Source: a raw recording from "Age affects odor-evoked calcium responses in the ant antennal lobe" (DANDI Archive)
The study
The authors use volumetric two-photon calcium imaging in living clonal raider ants (Ooceraea biroi) to ask whether odour coding in the antennal lobe differs between young, nurse-like workers (about two weeks old) and older, forager-like workers (about two months old). Ants received five general odorants, two alarm pheromones or paraffin oil solvent, with odours at 3% or 48%.

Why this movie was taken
It is one of many recordings in that comparison, not chosen for what it shows. A 61-day-old worker (clonal line B; ie1-DsRed, ObirOrco-QF2, 15xQUAS-GCaMP6s) was given 3% 3-hexanone, a general odorant, triggered from 2.4 to 7.4 s. GCaMP6s reports calcium in Orco-positive olfactory sensory axons in the glomeruli. Right antennal lobe; up is lateral, right is anterior (the display may be rotated or mirrored). Top row: mean of 4 planes, 25-70 µm deep; bottom: mean of 4 planes, 85-130 µm. Left: fluorescence, contrast set per row; right: dF/F against the first 3 volumes (dark grey no change, brighter a rise, black a fall). 40 volumes, 1.21 s apart, 0 to 47.18 s; 0.385 µm per pixel. Only 8 of 33 planes are used, so some glomeruli are missed. Planes are aligned in x and y only; depth shifts can cause flicker or mottling, and bleaching can cause slow dimming.

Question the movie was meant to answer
Does calcium in the antennal lobe change around the odour stimulus in this older ant, and if so where, when and for how long?

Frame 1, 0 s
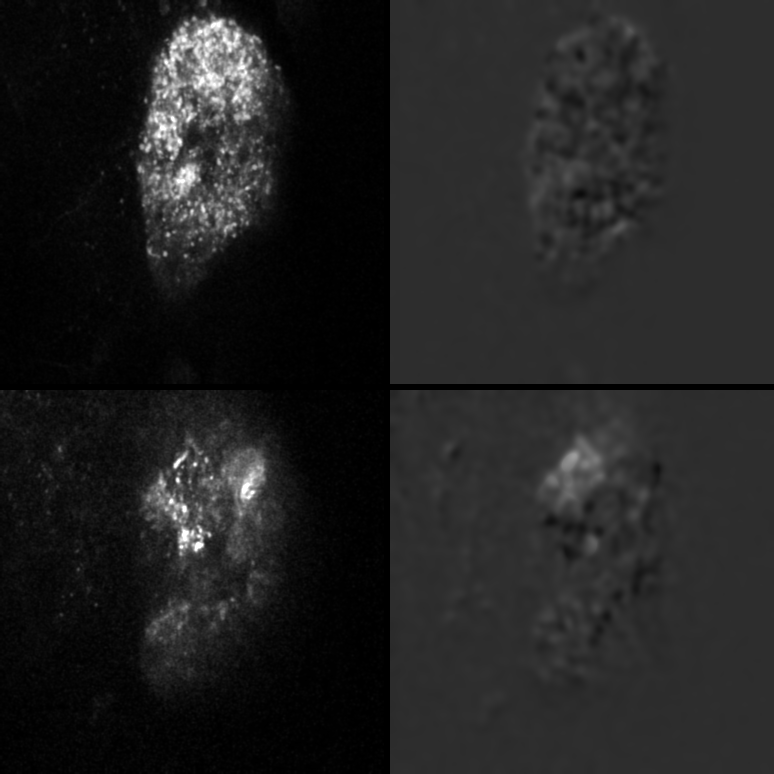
The antennal lobe is the ant's first olfactory relay. Sensory neurons in the antenna pair the co-receptor Orco with a tuned odorant receptor, and from other work, axons of neurons sharing a receptor converge on the same glomerulus, of which this species has roughly 500. Odour binding depolarises the neurons, and spikes open calcium channels in their terminals, so GCaMP6s here reports sensory input; projection neurons and local interneurons are unlabelled. In 2.4 s, 3-hexanone will test which glomeruli a general odorant recruits in an older worker, and for how long.

Before odour, Orco-positive axons already fill the shallow lobe as a dense, granular neuropil of fine terminals, with one brighter compact cluster near its middle. Deeper, coarser bright processes run beside a rounded, glomerulus-like structure on the anterior side, while medial neuropil is dim. This brightness mixes sensor level, axon density and resting calcium, so it does not by itself mean activity.

The shallow neuropil shows only fine mottling in dF/F, but a lateral patch of deep axons sits above baseline. Because this volume belongs to the baseline, that patch must dip in the next two; spontaneous calcium activity or a small depth shift could explain it, but not the odour.

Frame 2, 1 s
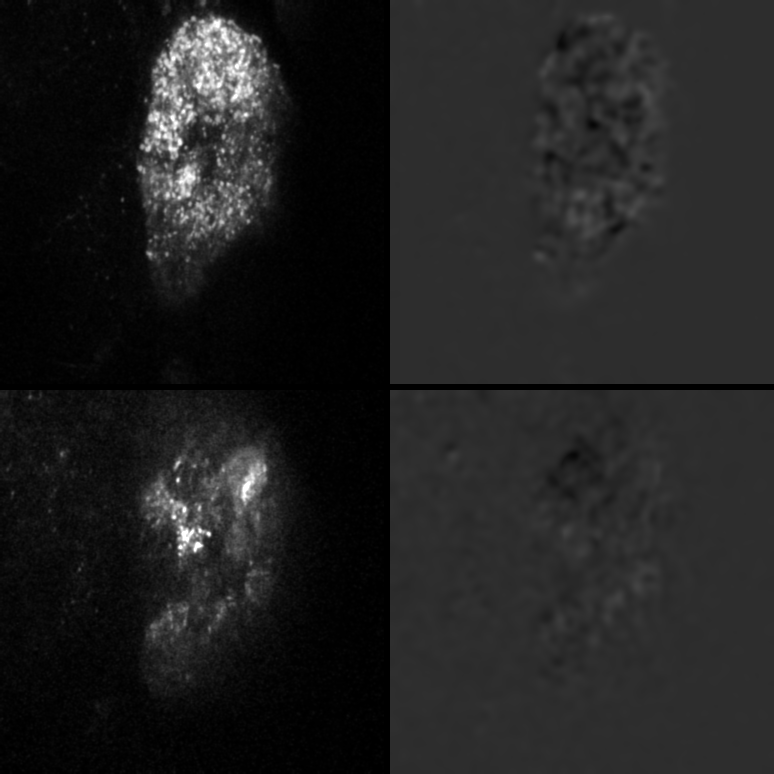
The sensory axons are still at rest, with odour more than a second away, and the one clear change is that the lateral patch of deep axons falls from above baseline to slightly below it. This confirms the dip expected from the first note. A burst of spontaneous firing ending just as recording began could do this, since GCaMP6s can lose much of its signal in about a second. A small depth shift of the brain is more likely. The coarse, bright lateral processes thin out in the fluorescence as if leaving the sampled planes, while the deep anterior-medial edge goes from dark to faintly bright, and the shallow mottling rearranges without any glomerulus-shaped rise. Calcium release from a single receptor class would instead brighten or dim a compact glomerulus.

The brighter shallow cluster and the anterior deep glomerulus keep their form, so the map of inputs is stable. A response in the lateral deep patch will need to outlast and exceed this swing to be credible.

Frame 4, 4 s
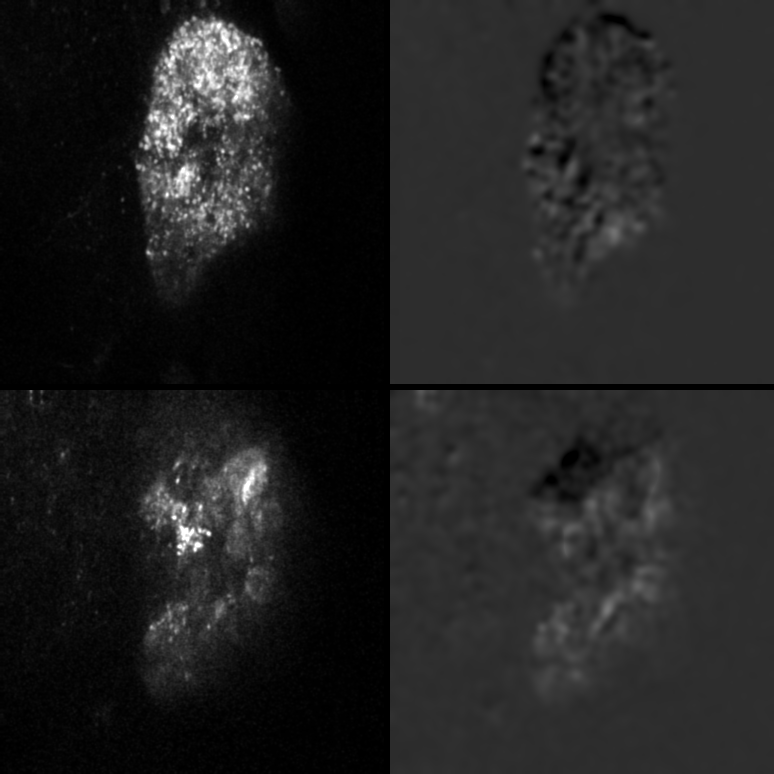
The sensory axons are now about a second into the odour command, yet no glomerulus has clearly responded. The deep lateral patch turns strongly negative by 2 s, at or before odour onset, and stays dark at 4 s. Since its fall began before the trigger, odour-driven inhibition of those neurons is unlikely; tissue sliding or tilting through the sampled planes remains the better reading.

The new rises fit that too. Deep medial and anterior axons brighten weakly as streaks and rims while the anterior glomerulus keeps its form, and the shallow lobe darkens along its lateral margin and shows paired light and dark grains posteriorly, as displaced bright terminals would.

One soft rise, in the shallow medial-anterior neuropil, is less edge-like and could be the first calcium entry into odour-activated terminals. Vapour must still travel to the antenna and GCaMP6s takes time to brighten, so growth at a fixed place will be the test.

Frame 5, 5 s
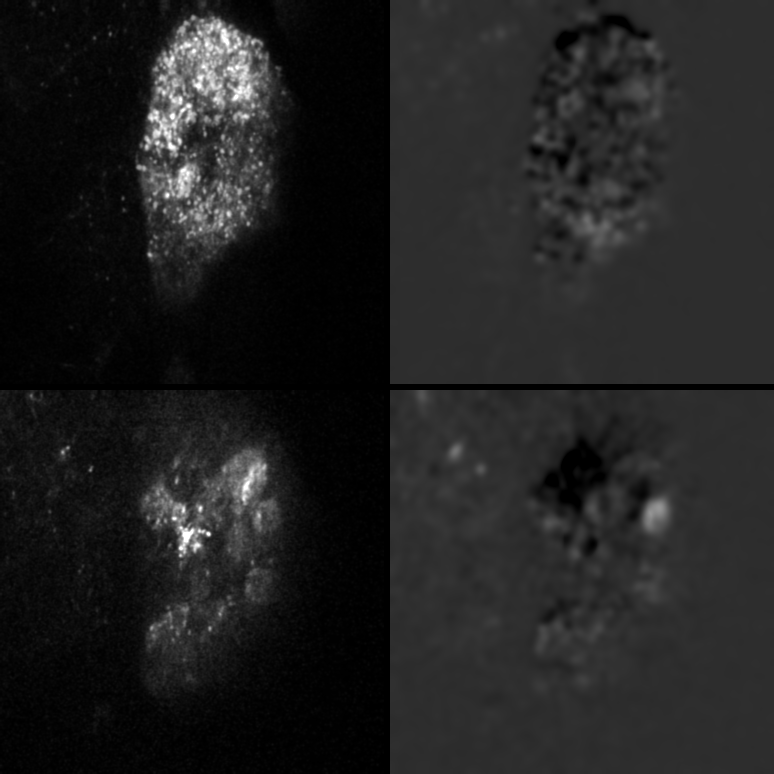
Calcium has probably begun to rise in the terminals of one sensory neuron class, about 2.4 s into the odour command. A compact, filled spot appears in the deep anterior lobe, just medial to the bright anterior glomerulus, and a rounded glomerulus-like structure brightens there in the fluorescence. Axons sharing a receptor converge on one glomerulus, so odour-driven spiking should light a whole, bounded unit like this. The delay would cover vapour delivery, receptor activation and the sensor's rise.

Some caution remains, because a dark area beside the spot and the deepening lateral dark patch show that tissue is still shifting, which could bring a brighter glomerulus into the sampled planes. The weak medial streaks at 4 s have meanwhile faded, as motion would predict.

The shallow rise I flagged earlier has spread posteriorly along the medial margin rather than growing in place, so it is now a weaker candidate. Persistence of the deep spot, then decay after 7.4 s, would support an odour response.

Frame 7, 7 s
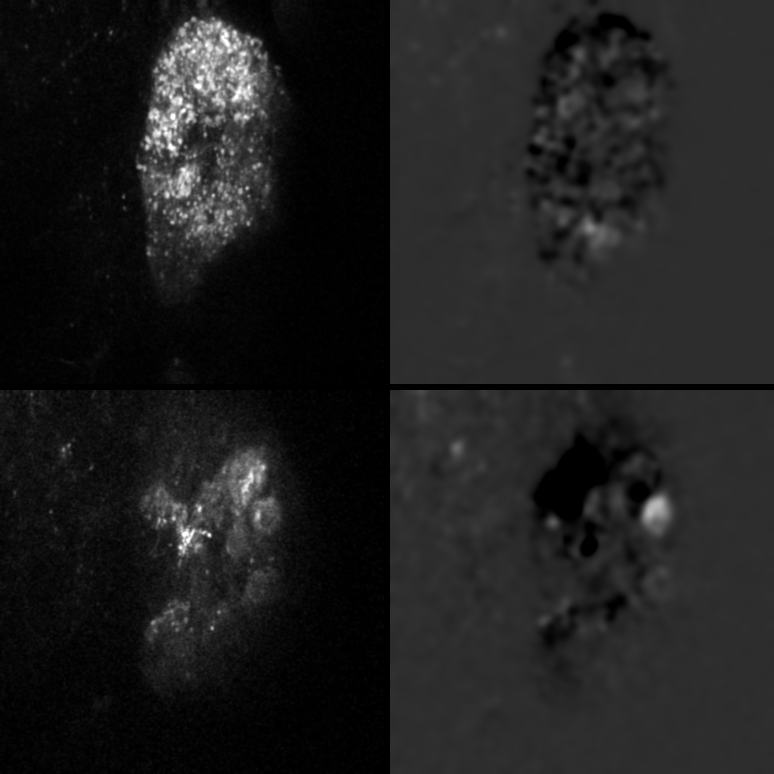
One sensory neuron class is very probably responding to 3-hexanone and keeps calcium high in its glomerulus while the odour command is still on. The compact spot just medial to the bright anterior glomerulus strengthens by 6 s and persists at 7 s, without obvious adaptation. Sustained receptor current and spiking would keep refilling these terminals with calcium faster than they clear it.

The depth-shift explanation I raised for this spot is now much weaker. The deep lateral patch returns almost to baseline at 6 s, then goes darker than before at 7 s, yet the spot stays bright through both. That reversal fits tissue moving out of and back into the sampled planes, perhaps from muscle or haemolymph pumping, and not odour-driven inhibition.

In the shallow lobe, medial terminals brighten most at 6 s and shrink to a smaller patch by 7 s. This may be a weaker second input, but the surrounding mottling still shifts. Most sampled neuropil shows no comparable, glomerulus-shaped rise.

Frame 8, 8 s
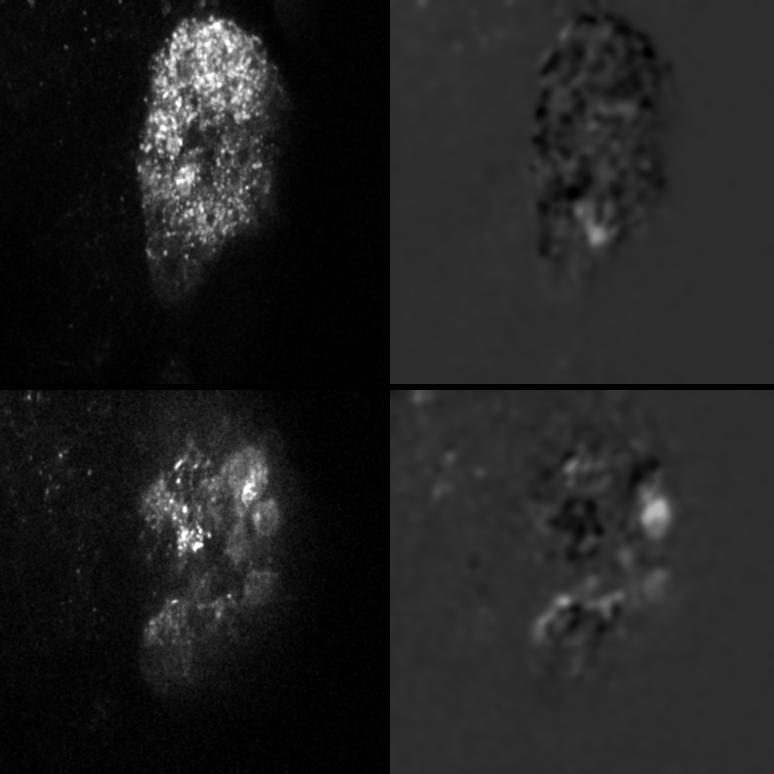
The sensory neuron class feeding the anterior deep glomerulus still holds high calcium about a second after the odour command ended at 7.4 s. Its compact spot is as bright as at 7 s and stays in place while the lateral dark patch collapses and coarse lateral axons reappear in the fluorescence. Tissue has therefore slid back towards its baseline depth without removing the signal, which strengthens the odour reading. Residual vapour, slow receptor shut-off and GCaMP6s decay could each prolong it; this one volume cannot separate them.

A second, weaker input may be joining. Further medially along the anterior edge, a rounded glomerulus-like structure, only faintly raised at 7 s, is now slightly brighter and more filled. In the shallow lobe, medial terminals also stay raised but the patch has changed shape, so it remains tentative.

Bright and dark rims around the posterior-medial deep neuropil are probably displaced axons, since they outline the structure without filling it.

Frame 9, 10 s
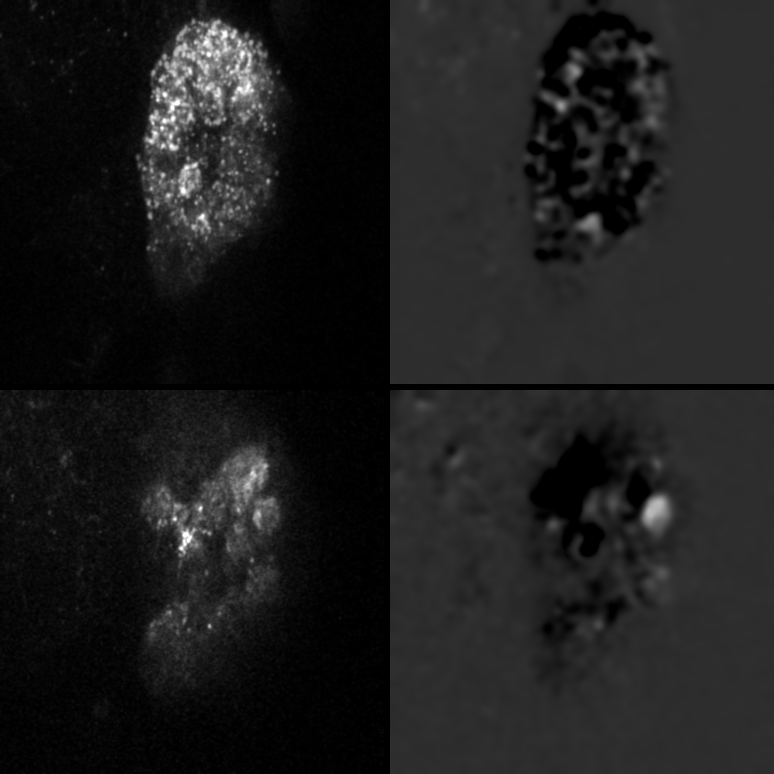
The terminals of the responding sensory neuron class still hold high calcium, about 2.3 s after the odour command ended. Their glomerulus, just medial to the bright anterior one, stays filled and about as bright as at 8 s, even though the brain has now made its largest shift so far. One GCaMP6s decay would probably have dimmed it noticeably by now, so lingering vapour or continued receptor firing probably contributes. Its exact amplitude is less trustworthy during this movement.

The broad darkening elsewhere is unlikely to be inhibition of the sensory axons. Coarse lateral axons drop out of the deep planes, the shallow grains rearrange into mixed light and dark, and the bright posterior-medial rims fade or turn dark, as displaced tissue would. A muscle contraction is a plausible cause.

The tentative second glomerulus, further medially, is now patchier and no stronger, so its case weakens. The shallow medial rise shrinks to a small remnant and remains unresolved.

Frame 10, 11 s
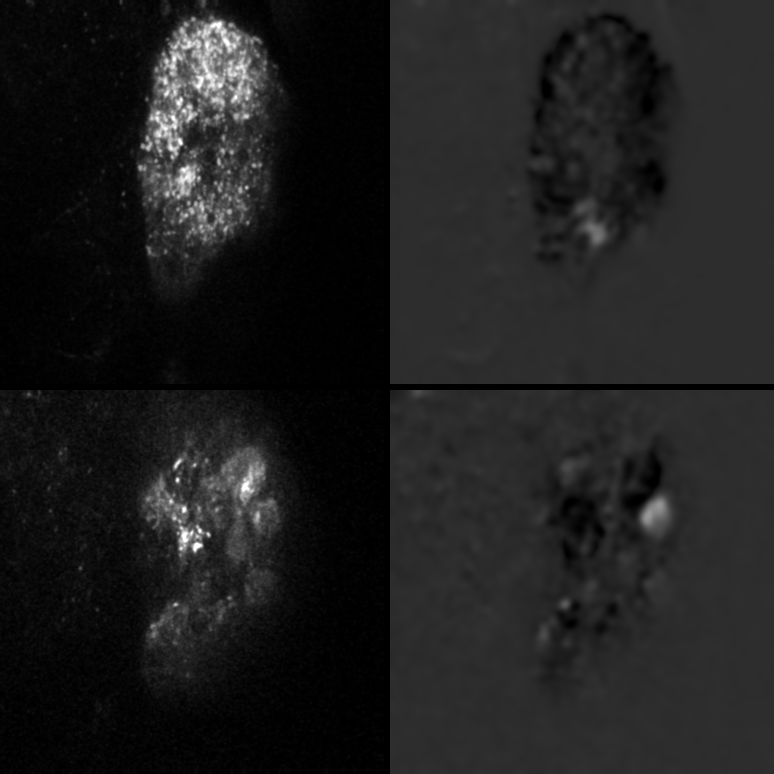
The responding sensory neuron class is probably just starting to clear calcium from its terminals, about 3.5 s after the odour command ended. Its glomerulus stays filled and in place but its rise is about a quarter smaller than at 10 s. One step during a depth change is weak evidence of decay, so the following volumes must confirm it.

The brain has slid most of the way back: coarse lateral axons reappear in the deep planes, the large lateral darkening disappears, and the shallow grains settle to a mild dip. This quick reversal again argues against inhibition there.

The shallow medial terminals now stand out as an irregular, two-part patch while their surroundings quieten, so an input there stays possible. The tentative deep glomerulus further medially falls almost to baseline. It was brightest at 8 s, when the posterior-medial rims also brightened, so depth changes may have inflated its rise or may be hiding it now; it remains unresolved.

The bright anterior glomerulus, just lateral to the responder, stays partly dark. Residual displacement or reduced firing in its own neurons could explain this.

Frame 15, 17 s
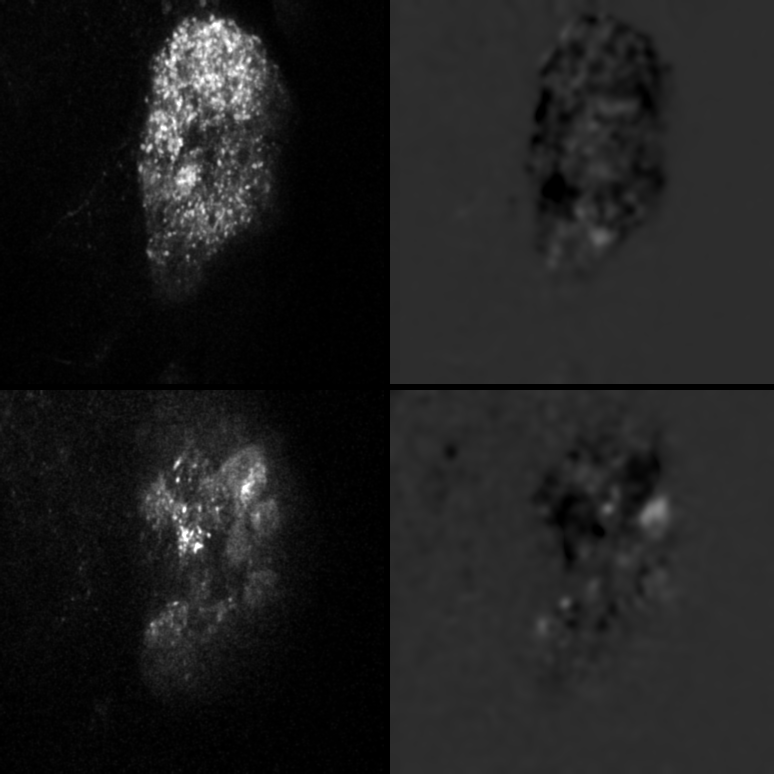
The responding sensory neuron class is slowly clearing calcium from its terminals, but remains well above baseline about 9.5 s after the odour command ended. Its glomerulus is already about a third below its peak at 12 to 13 s and roughly half of it by 16 to 17 s, looking less evenly filled, which confirms the decline suspected at 11 s. GCaMP6s alone should fade faster, so lingering 3-hexanone or slow receptor shut-off probably keeps these axons firing.

The shallow medial terminals do not share that course. Their irregular patch strengthens again from 12 to 15 s, while the responder is fading, then weakens at 16 and 17 s. Such an excursion suits shifting tissue at least as well as a second odour-driven input, which stays unproven.

The bright anterior glomerulus stays dark in every volume, by more than the several per cent lost across the lobe, so uniform bleaching alone is unlikely. The deep lateral patch beside it brightens from 13 to 16 s and disappears by 17 s. Reduced firing is therefore somewhat more plausible in that glomerulus, but a lasting tissue offset could do the same. The tentative medial glomerulus rises only briefly near 13 s, together with the posterior-medial rims, so it remains uncertain.

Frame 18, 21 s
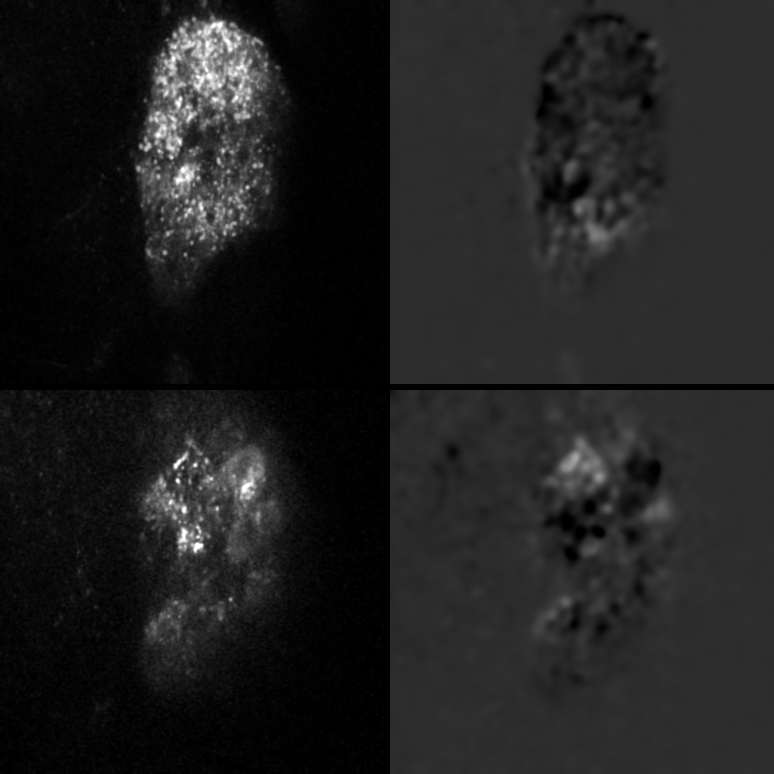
The responding sensory neuron class has probably cleared most of its odour-evoked calcium by 21 s, about 13 s after the odour command ended. Its anterior deep glomerulus is still compact and bright at 18 s, then drops at 19 s and keeps about a third of its peak rise at 21 s, with a less distinct outline in the fluorescence. The slow decline fits fading receptor drive and calcium extrusion, but the last step coincides with a brain shift, so its speed is uncertain.

That shift shows in the deep lateral axons, which go from near baseline to strongly bright within one volume and stay so at 21 s, while coarse processes sharpen in the fluorescence. This is the patch that swung before odour, so tissue re-entering the planes is likelier than a delayed response.

The tentative glomerulus further medially brightens again at 18 s with the posterior-medial rims and is gone at 19 s. A weak response seen only at some depths, or movement alone, could give this. The shallow medial patch persists and is broader and more mottled at 21 s, so it does not decline with the responder.

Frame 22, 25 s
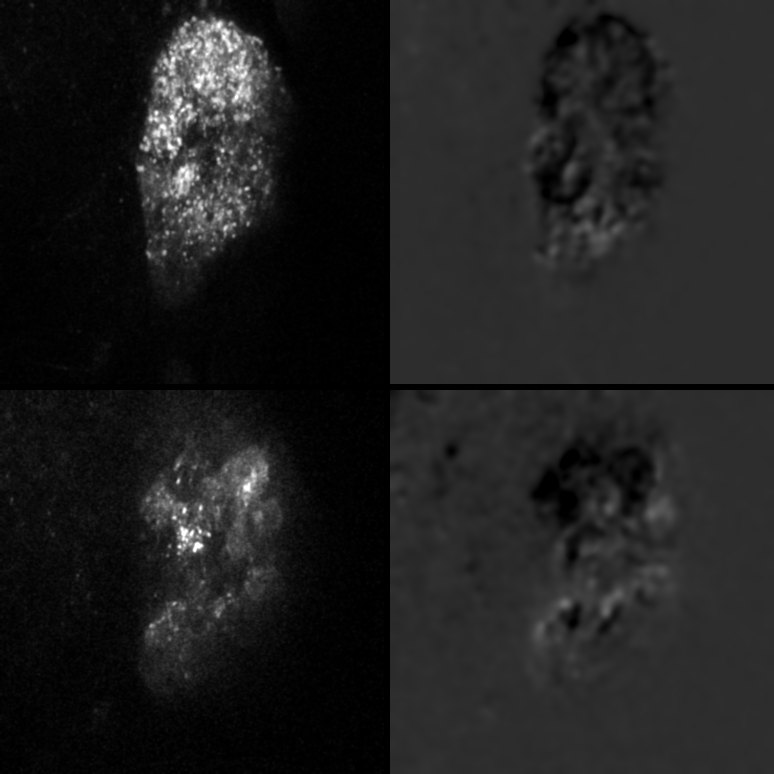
The responding sensory neuron class keeps a small, shrinking excess of calcium in its terminals about 18 s after the odour command ended. Its anterior deep glomerulus fades over successive volumes from 21 to 24 s, then looks clearer at 25 s, when its rounded outline also returns in the fluorescence. That uptick comes with a brain shift, so it is not evidence of renewed firing. It suggests that part of the sharp drop at 19 s was also a change in depth. Real decay is still likely, because the spot was much brighter at 7 s, when the deep lateral axons were similarly dark.

Those lateral axons stay raised through 24 s, then fall well below baseline within one volume as their coarse processes thin out. Tissue leaving the planes explains this better than sudden silencing, and rules against a delayed odour response.

The shallow medial patch persists but breaks into mottling at 25 s, and a dark crescent borders the bright cluster, as displacement would produce. A second input remains unproven.

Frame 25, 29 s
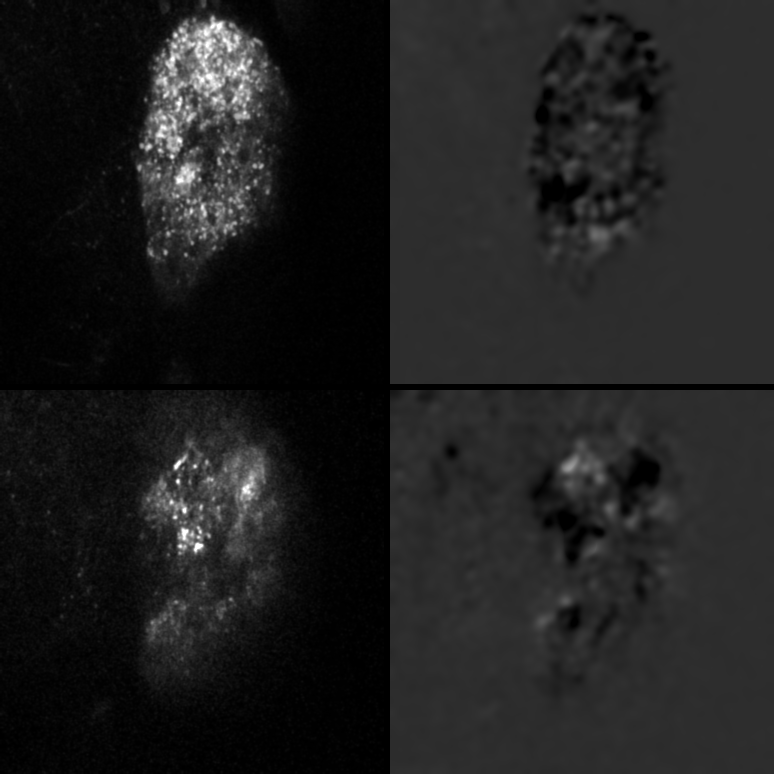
The responding sensory neuron class holds at most a faint calcium excess about 22 s after the odour command ended, with no sign of renewed firing. Its anterior deep glomerulus is close to baseline at 27 and 29 s but clearer at 25 and 28 s, when the deep lateral axons are lower. What remains visible therefore depends on depth as well as on slow clearance.

The strongest changes probably come from the brain rocking. Deep lateral axons go from dark at 25 s to bright at 27 s, drop back at 28 s and brighten again at 29 s, while the posterior-medial rims do the opposite. Opposite swings at the two ends of the lobe, reversing within one volume, suit tissue tilting or sliding through the planes better than alternating bursts of firing.

The bright anterior glomerulus remains dark, but its darkness deepens and eases with this rocking, so reduced firing is less likely than I suggested at 17 s. The shallow medial patch persists beside displaced dark grains, so a second input stays unproven.

